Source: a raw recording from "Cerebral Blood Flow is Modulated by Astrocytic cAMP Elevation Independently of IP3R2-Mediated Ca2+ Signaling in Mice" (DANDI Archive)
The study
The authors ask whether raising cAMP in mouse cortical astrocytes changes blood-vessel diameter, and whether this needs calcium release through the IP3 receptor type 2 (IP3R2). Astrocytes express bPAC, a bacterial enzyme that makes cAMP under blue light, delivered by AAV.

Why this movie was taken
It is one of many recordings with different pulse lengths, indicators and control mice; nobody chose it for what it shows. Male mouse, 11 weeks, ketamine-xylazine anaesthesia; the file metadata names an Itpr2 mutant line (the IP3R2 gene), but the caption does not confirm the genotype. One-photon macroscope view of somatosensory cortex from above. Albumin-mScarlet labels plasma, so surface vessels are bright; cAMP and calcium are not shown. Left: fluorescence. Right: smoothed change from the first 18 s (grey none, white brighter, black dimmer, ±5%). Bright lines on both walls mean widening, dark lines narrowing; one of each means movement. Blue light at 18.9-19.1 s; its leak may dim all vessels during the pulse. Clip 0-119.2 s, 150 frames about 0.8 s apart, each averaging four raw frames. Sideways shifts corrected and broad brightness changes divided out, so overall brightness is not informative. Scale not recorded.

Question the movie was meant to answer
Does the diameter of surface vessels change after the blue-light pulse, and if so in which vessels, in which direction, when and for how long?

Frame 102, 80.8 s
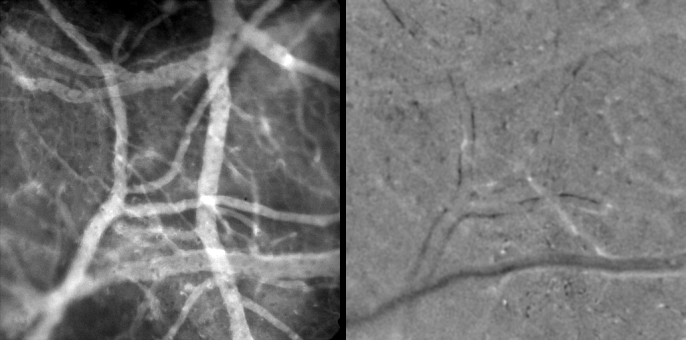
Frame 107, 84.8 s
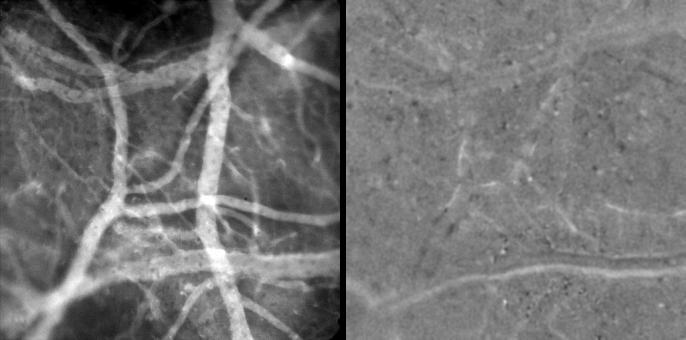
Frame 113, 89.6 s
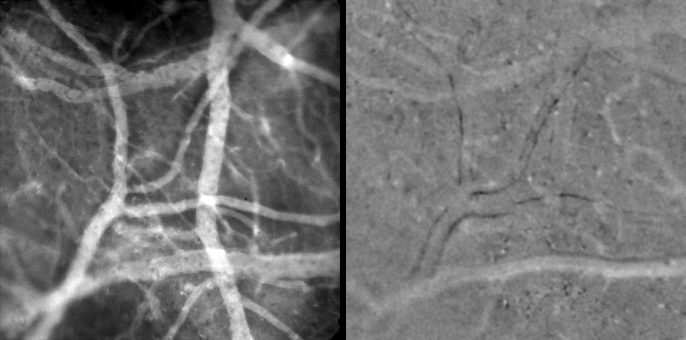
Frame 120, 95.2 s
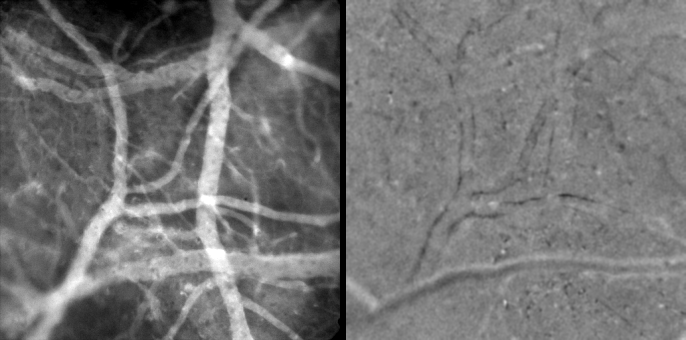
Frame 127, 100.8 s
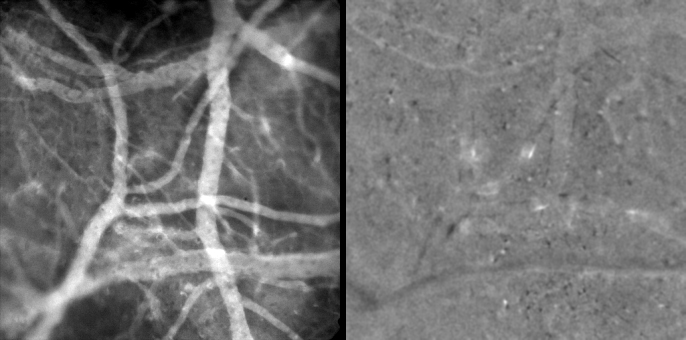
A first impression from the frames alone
Sustained constriction breaks into rhythmic release and re-constriction across the network. Seen: abrupt releases near 82, 100 and 116-117 s, each followed by renewed dark paired walls except the last, where the movie ends. Some branches pass 1-4% beyond baseline. Intervals of about 17-19 s lie in the range known for arteriolar vasomotion. The early widening at 0 s, dip near 16 s, rebound at 22-24 s and dip at 30 s are smaller and less regular. Inference: raised tone may have pushed smooth muscle into a stronger, more synchronous oscillation, so the pulse might change the rhythm rather than mean diameter. Three releases are too few to establish this.

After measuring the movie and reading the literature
Brain-surface arteries reopen together twice; likely ordinary vasomotion
About a minute after a brief light flash meant to raise cAMP in astrocytes, seven measured stretches of narrowed artery on one mouse's brain surface reopened together twice, 19 seconds apart, and narrowed again; the same arteries make similar waves in another recording, including just before its flash, so this is most simply the normal slow pulsing of arteries, though the cause was not tested.

What is missing comes first: no record of pressure, breathing or neural activity, no usable control artery, no same-pulse repeat in this field and no long untouched baseline. What follows establishes an event, not its cause.

The event is real. Seven of 7 arterial segments, in one connected network of one mouse, widen with half-rise at 80.7-81.7 s and again at 99.6-100.4 s, by 1.4-5.3% and 1.6-6.3%, and narrow after each. A third release is only 0.5-2.4%. The result holds at three edge thresholds; walls separate while position and focus stay flat. The large central vessel changes by only 0.1-0.3%, although it follows weakly in time, r=0.51.

The story told about it is weaker. The network already swung together at 20-40 s, r=0.87, so the narrowing did not break into movement for the first time. Main peaks are 12.8, 48.8 and 19.2 s apart. Narrowing was drifting in before the light.

In the other bPAC vessel movies the full sequence occurs in 0 of 3, whereas coherent arterial waves precede the pulse in 3 of 3, in two mice. In the same field, movie 174 swings before its pulse, peaks at 36, 54 and 66 s and then quiets, the reverse order. Its baseline may follow earlier pulses, so it shows that no immediate pulse is needed, not that an untouched brain does this.

Against my reading, the late rise in variability exceeds stationary noise even after allowing for choice of window, P=0.005 or 0.032 depending on the model, and the late window is also larger than the pre-pulse one in 170 and 145, though twice as long. Waxing and waning vasomotion is not stationary, so this does not identify the pulse as cause. In another mouse given the same pulse, the cAMP signal was at or below baseline by 60 s, with bleaching uncorrected.

Processing could not create walls that separate in arteries only. Excerpting raw frames 231-830 does limit the baseline to 18 s and cuts the third release; averaging to 0.8 s hides heartbeat and breathing.

Nearest opened paper: PMC10487464, where spontaneous diameter dynamics identify arterioles in a closely similar preparation. Arteriole-dominated irregular oscillation of about 3% (PMC10942987) and a 0.02-0.06 Hz pial component (PMC8289703) are known. The source paper was not found. Nothing new is established.

I conclude ordinary vasomotion, about 75% (inferred); a systemic driver about 12%; an effect of the pulse on rhythm about 10%, suggested by one movie and unrepeated.

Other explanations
(1) The pulse raised tone and later produced a stronger, more synchronous oscillation (first reader). About 10%. For: the late rise above; in isolated arteries vasomotion appears during constriction (PMC7418934). Against: sequence in 0 of 3 other bPAC vessel movies; opposite order in 174; release 1 comes about 62 s after the pulse; narrowing drifting in before the pulse; coherent swing at 20-40 s. Untested: a naive baseline. 174 and 170 may follow earlier pulses in this mouse, so their pre-pulse waves are not proof of an untouched state.
(2) Systemic driver: blood pressure, pCO2, breathing, or lightening ketamine-xylazine anaesthesia. About 12%. For: segments move within about 1 s; the central vessel weakly follows. Against: nothing decisive; not recorded.
(3) Direct relaxation of smooth muscle by blue light (PMC5290324). Under 1% for releases at 80-103 s; it could add to the early change at 20-24 s.
(4) Motion, focus, threshold or brightness artefact. About 1%. Against: walls separate, focus and shift flat, same result at three thresholds. Core brightness rose 0.1-2.7% in most segments at the releases, with falls of 0.2-1.0% in two, and did not change in the central vessel; half-height widths are scaled to each frame's core, so this does not produce the widening.

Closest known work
Nearest: PMC10487464 (passages opened). Same: astrocytic optogenetics, plasma label, thinned-skull macroscope imaging of mouse somatosensory pial vessels; arterioles recognised by 'spontaneous diameter dynamics'; spontaneous vasomotion compared before and after repeated stimulation (mean diameter and coefficient of variation unchanged). Differs: Gq/calcium rather than cAMP, awake mice, 10 min windows. Left as new: nothing established; only the untested possibility that a cAMP pulse alters late rhythm.
PMC10942987 (passages opened): vasomotion in arterioles but not venules of anaesthetised mice, near 0.1 Hz, radius amplitude about 3.3%, peak-interval SD about 6.7 s. Same: mainly arterial, similar amplitude, irregular. Differs: faster, pentobarbital, no astrocyte stimulation.
PMC8289703 (passages opened): rat pial arteriole diameter components, with a 0.02-0.06 Hz band that contains 1/19 s. Differs: rat hypertension study.
PMC12096159 (passages opened): spontaneous pial vasomotion at 0.04-0.13 Hz in awake mice. Differs: amyloid study.
PMC7418934 (passages opened): vasomotion of about 0.05-0.2 Hz during agonist constriction. Differs: ex vivo rat mesenteric arteries.
PMC5290324 (passages opened): blue light alone dilates arterioles under ketamine-xylazine. Differs: prompt dilation, no later rhythm.

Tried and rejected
Artefact of motion, focus, edge threshold or brightness correction: rejected.
Three regular releases: rejected; two large, the third small and cut off; network intervals 12.8, 48.8, 19.2 s.
Travelling wave: half-rises span about 1 s, close to one 0.8 s frame, so no direction can be read.
First surrogate test used windows chosen after the fact; replaced by a maximum over window positions, which weakens but does not remove the excess.
Movie-wide correlations for 170 and 145 mixed inactive vessels with active arteries and understated their coherence; replaced by the active segments only.
Upper-right branch and lower central vessel: single-frame width failures, discarded.
Control 148: little weight, as no artery can be recognised by activity.

